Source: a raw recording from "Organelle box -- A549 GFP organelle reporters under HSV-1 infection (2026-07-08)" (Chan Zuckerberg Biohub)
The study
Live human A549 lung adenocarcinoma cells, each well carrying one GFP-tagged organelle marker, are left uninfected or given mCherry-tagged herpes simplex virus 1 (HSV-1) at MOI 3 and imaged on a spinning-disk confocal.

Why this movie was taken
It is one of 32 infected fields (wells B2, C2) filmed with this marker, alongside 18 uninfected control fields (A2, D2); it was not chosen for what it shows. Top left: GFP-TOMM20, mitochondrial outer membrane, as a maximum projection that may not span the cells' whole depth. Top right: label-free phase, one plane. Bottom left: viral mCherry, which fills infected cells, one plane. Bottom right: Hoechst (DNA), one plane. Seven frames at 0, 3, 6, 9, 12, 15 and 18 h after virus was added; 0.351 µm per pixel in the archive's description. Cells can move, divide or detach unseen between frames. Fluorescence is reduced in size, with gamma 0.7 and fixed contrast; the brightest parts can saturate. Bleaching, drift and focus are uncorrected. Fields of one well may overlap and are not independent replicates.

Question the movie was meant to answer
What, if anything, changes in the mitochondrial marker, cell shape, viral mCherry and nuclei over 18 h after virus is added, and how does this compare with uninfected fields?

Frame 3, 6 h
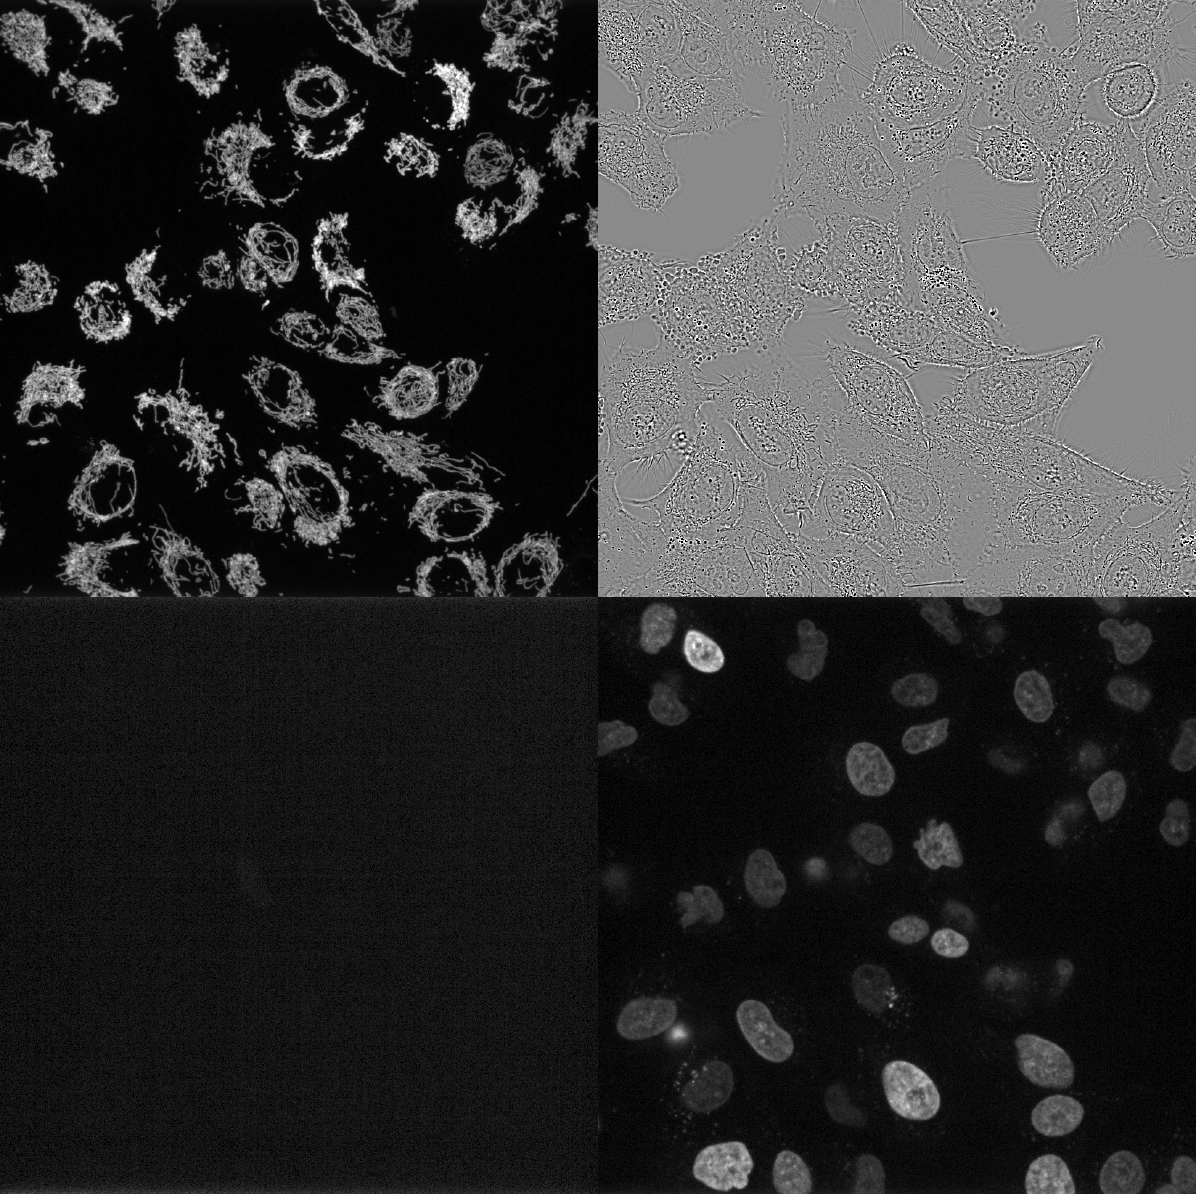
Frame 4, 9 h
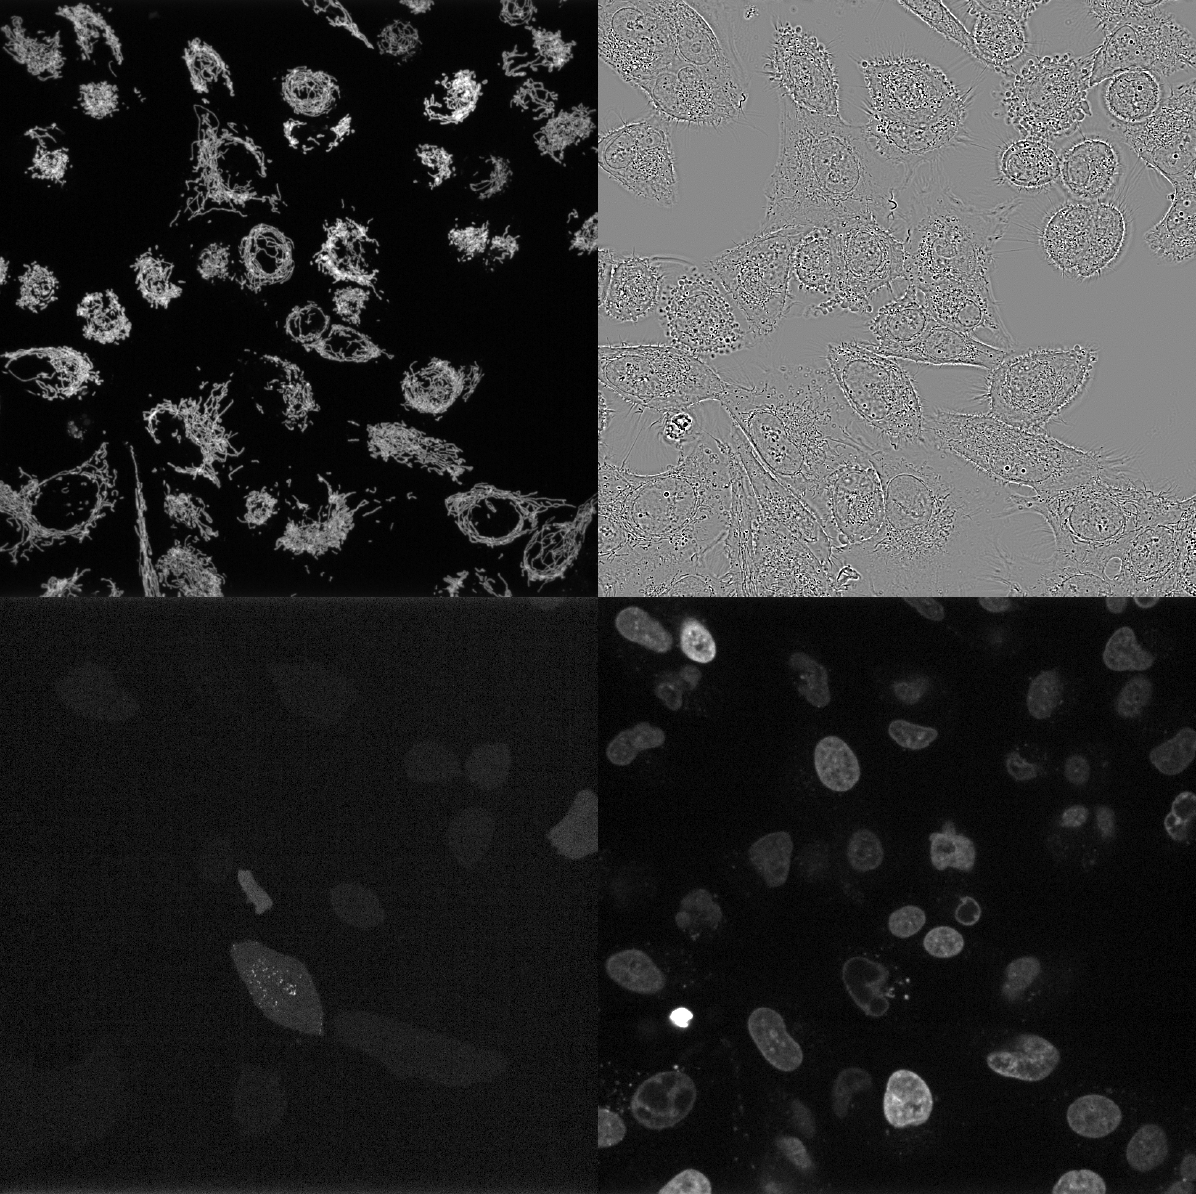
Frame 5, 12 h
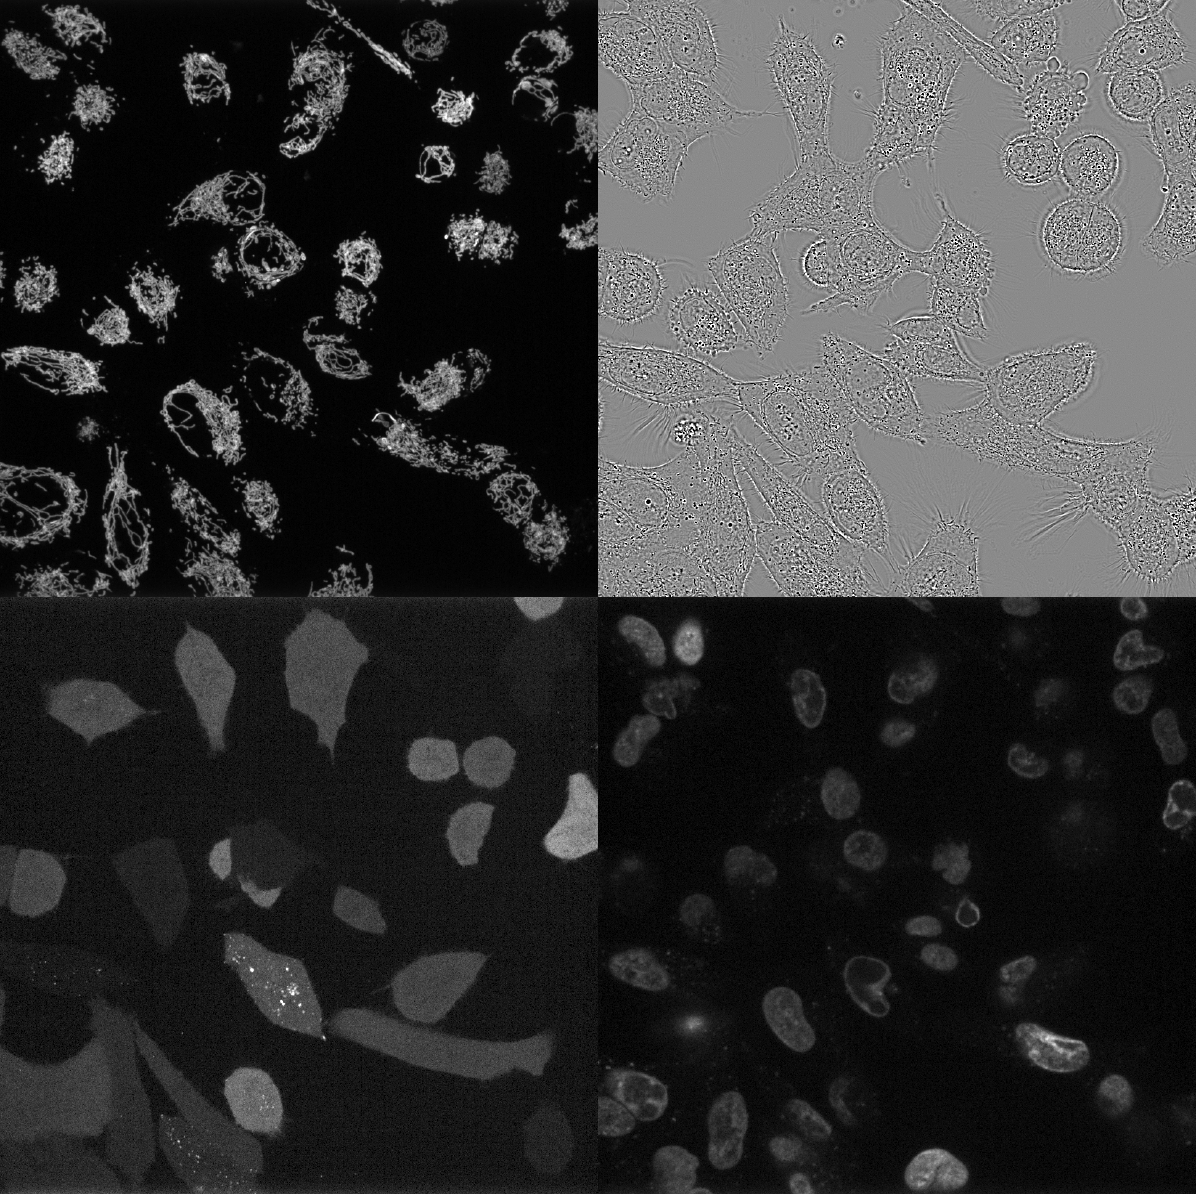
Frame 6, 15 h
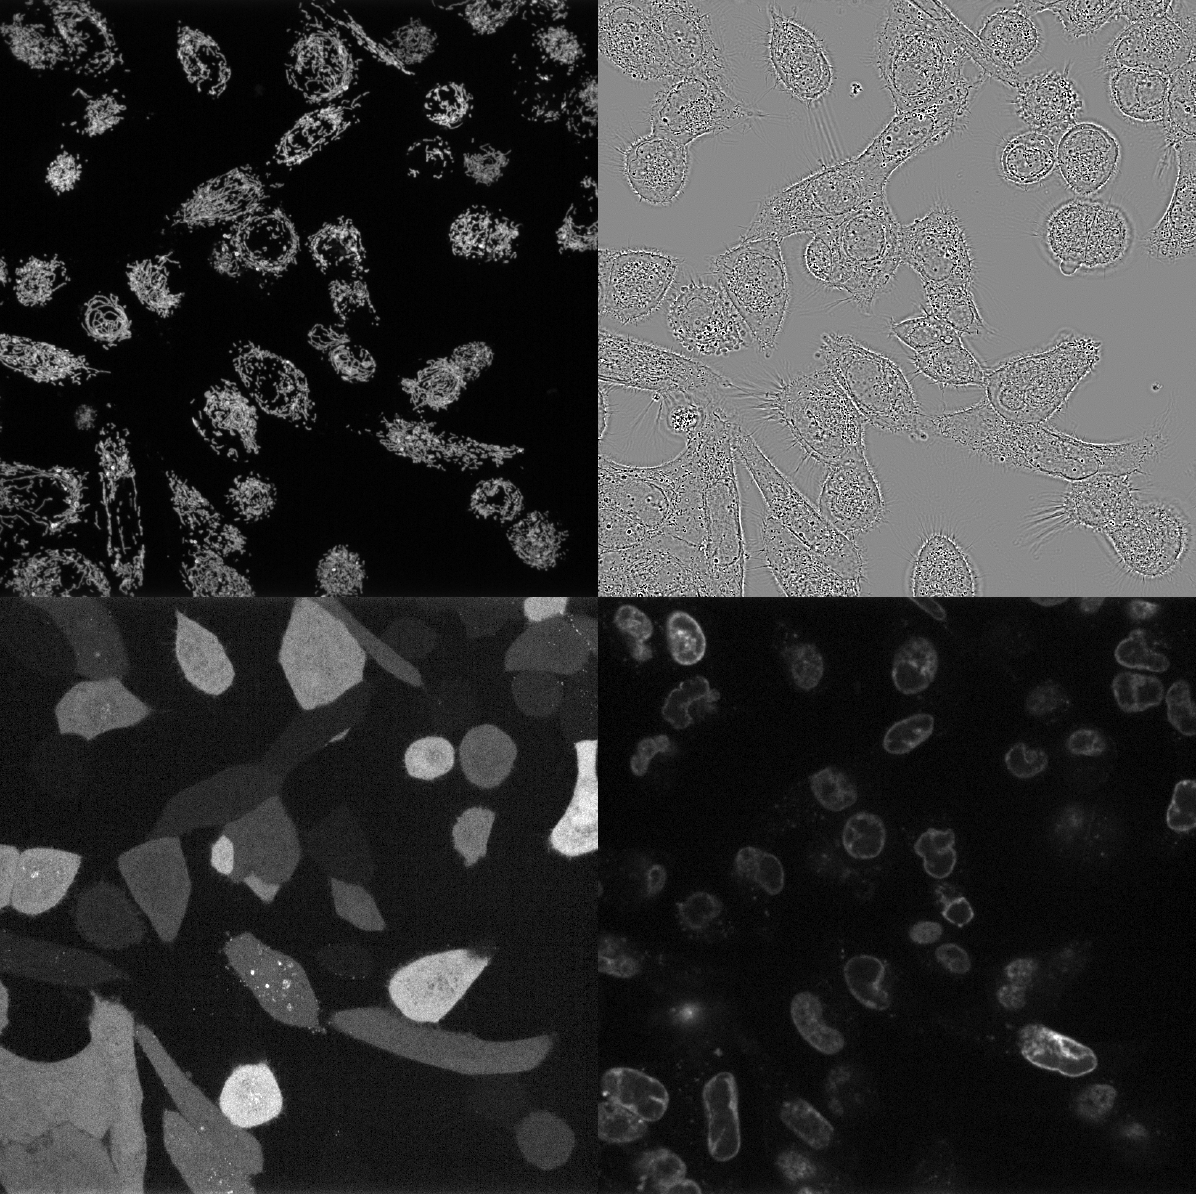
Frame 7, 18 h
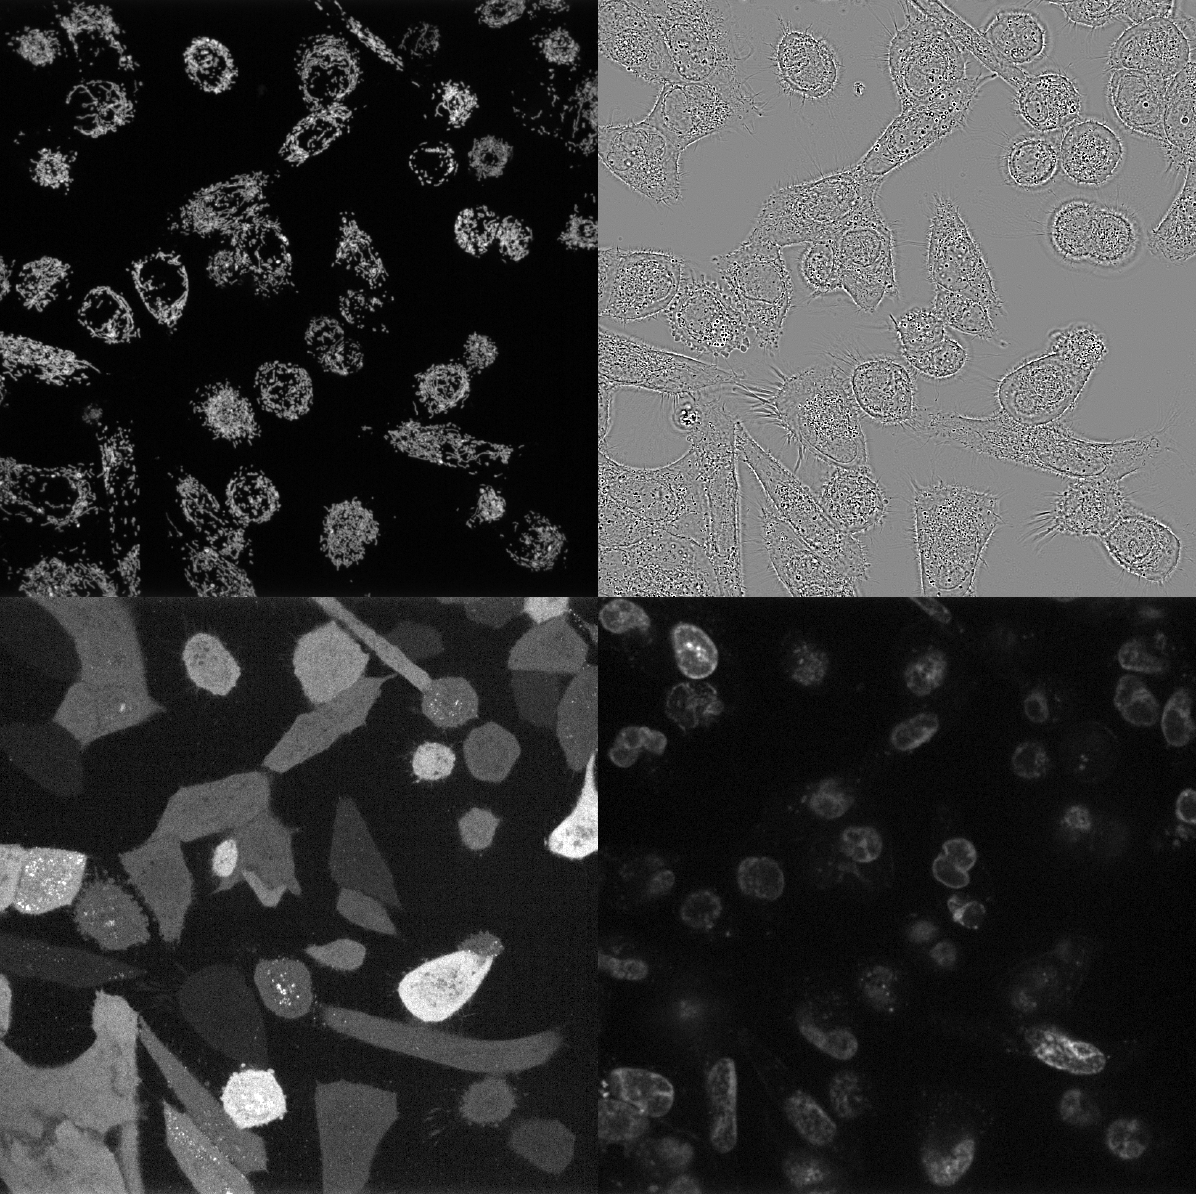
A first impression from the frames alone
Threads break in place: parallel mitochondrial strands become rows of short pieces without rounding. At 9 h the mitochondria of this cell form a needle-thin bundle. By 12 h they are an elongated basket of long strands, by 15 h two strand groups flank an elongated rim-stained nucleus, and by 18 h short pieces lie along the same lines while the outline barely changes. Identity across the gaps is probable, not certain. Keeping the original tracks argues for local division or lost fusion with the microtubule-aligned layout retained, rather than collapse from rounding. The fragmentation also seems to start at one end of the cell, which could mean a local trigger. Late fragmentation in HSV-1 infection is known; a spatially ordered break-up on preserved tracks is less described.

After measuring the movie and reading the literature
Mitochondrial threads can break without the cell rounding
In about half of the herpes-infected lung cells that could be followed (24 of 48, against 2 of 22 uninfected cells), mitochondrial threads became clearly more broken up between 12 and 18 hours, mostly in cells that had not rounded; whether the pieces stay on their original lines was not shown.

What fails first. The headline claim, that threads break in place on their original lines, is not shown. Around the nucleus the 18 h pieces lie no closer to the 15 h strands than shifted controls (3.55 against 3.31 px). After correcting for the stretched nucleus they lie closer than the typical shift, but 20% of shifts match as well. The earlier step, 12 to 15 h, matches well but nearly as well when mirrored, so it reflects two nuclear flanks, not individual threads. No front from one end is shown, the outline does narrow, and the 9 h bundle may belong to another cell. Microtubules were not imaged and HSV-1 ICP0 is reported to dismantle them.

What is seen. In the lower-left infected cell a cage of long threads at 12 h becomes strands and then short pieces, 4 to 32 to 49, with total length unchanged to 15 h and lower at 18 h. Threshold changes keep the first rise, and dimming the 12 h picture does not create it.

How general it is. Cells linked automatically from 12 to 18 h show at least a 1.5-fold rise in piece density in 24 of 48 infected cells against 2 of 22 uninfected. Among infected cells that neither rounded nor shrank, 21 of 39 did so; among those elongated throughout, 5 of 6. Rounding is therefore not required. The other half did not reach this mark and 14 of 48 did not rise. At field level all four infected fields first become more connected, with a minimum at 6-9 h, then fragment (for example 3.39, 1.90, 4.80 at 0, 9, 18 h in B2_11); two control fields show no dip, though one drifts upward to 4.08, so the gap at 18 h is modest. Cells and fields are nested, and linking favours cells that moved little.

Reading. The simplest account is ordinary late HSV-1 fragmentation seen in an elongated cell. Nuclear squeezing and a projection that may miss part of the depth could exaggerate the 18 h gaps; they explain the infected-control difference less well. Cause and mechanism, division or lost fusion, are untested at 3 h spacing.

What is known. No paper accompanies the record. PMC8609356 already reports fragmented TOMM20-stained mitochondria at 18 h of HSV-1, and PMC11045090, PMC9262197 and PMC7948757 report the earlier elongation. What remains is a live, same-cell view that fragmentation can come without rounding: a new case of a known kind.

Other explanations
1) Break-up in place on preserved microtubule tracks with a local trigger (first reader). For: length conserved and pieces strongly axial at 15 h (0.83). Against: 15 to 18 h line matching fails or is inconclusive, alignment falls by 18 h, no front, microtubules not imaged, HSV-1 ICP0 reported to dismantle them. About 10% in the strong form.
2) Nuclear elongation and cell narrowing thin or displace threads beside the nucleus. For: the sparsest rows at 18 h are there and length drops 237 to 96 px. Against: break-up in cells of other shapes. About 35% as a contributor at 18 h.
3) Maximum projection not spanning the cell depth, or a focus change, making gaps. For: projection depth unknown. Against: pieces stay sharp; infected/control difference under one acquisition. About 10% as main cause, more as contributor to the 18 h loss of length.
4) Bleaching or threshold. Dimming and threshold tests speak against it. About 2%.
5) Light damage alone. Controls on the same schedule mostly stay unchanged (2/22), but infected cells may be more sensitive. About 3%.
6) Wrong cell linked 9 to 12 h: about 30%; does not affect 12-18 h.

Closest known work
Nearest: PMC8609356 (opened): HSV-1-infected THP-1 cells at 18 h, anti-TOMM20, about 3 times more fragmented, smaller and more spherical mitochondria. Same marker protein, hour and late outcome; fixed cells, another cell type, MOI 0.2, no time course.
PMC11045090 (opened): elongation at 8-12 h in MEF; its discussion places fragmentation after 18 h, citing others. Same order; not the same live cells, and here break-up begins by 12-15 h.
PMC9262197 (opened) and PMC7948757 (opened): elongated, branched networks in infected U2OS and HFF cells; match the early phase and do not show late break-up.
PMC9414512 (opened passages): EHV-1 fragments neuronal mitochondria; cites fragmentation in HSV-1-infected keratinocytes.
PMC2882321 (opened): ICP0 dismantles microtubules, which weighs against preserved tracks.
PMC9366835 (opened): HCMV late fragmentation; HSV-1 by proteomics.
Left as new: only the same-cell live view, in A549, that many cells fragment without rounding.

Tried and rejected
Phase-image registration failed (correlation about 0.02), so matching used raw coordinates with a shift scan (best middle-zone match at the scan boundary, not accepted) and then nucleus-relative coordinates. End-to-end front: inconclusive. Bleaching: rejected by dimming. Median piece length: uninformative (3-5 px in all fields). Hand-drawn boxes were replaced for counting by automatic linking, which drops cells that moved much. A difference between rounding and non-rounding cells was not significant (9 rounding cells only). Not runnable here: matrix continuity, Drp1, microtubules, full z-stacks, finer time steps. Searches cover open PubMed Central titles and abstracts only.

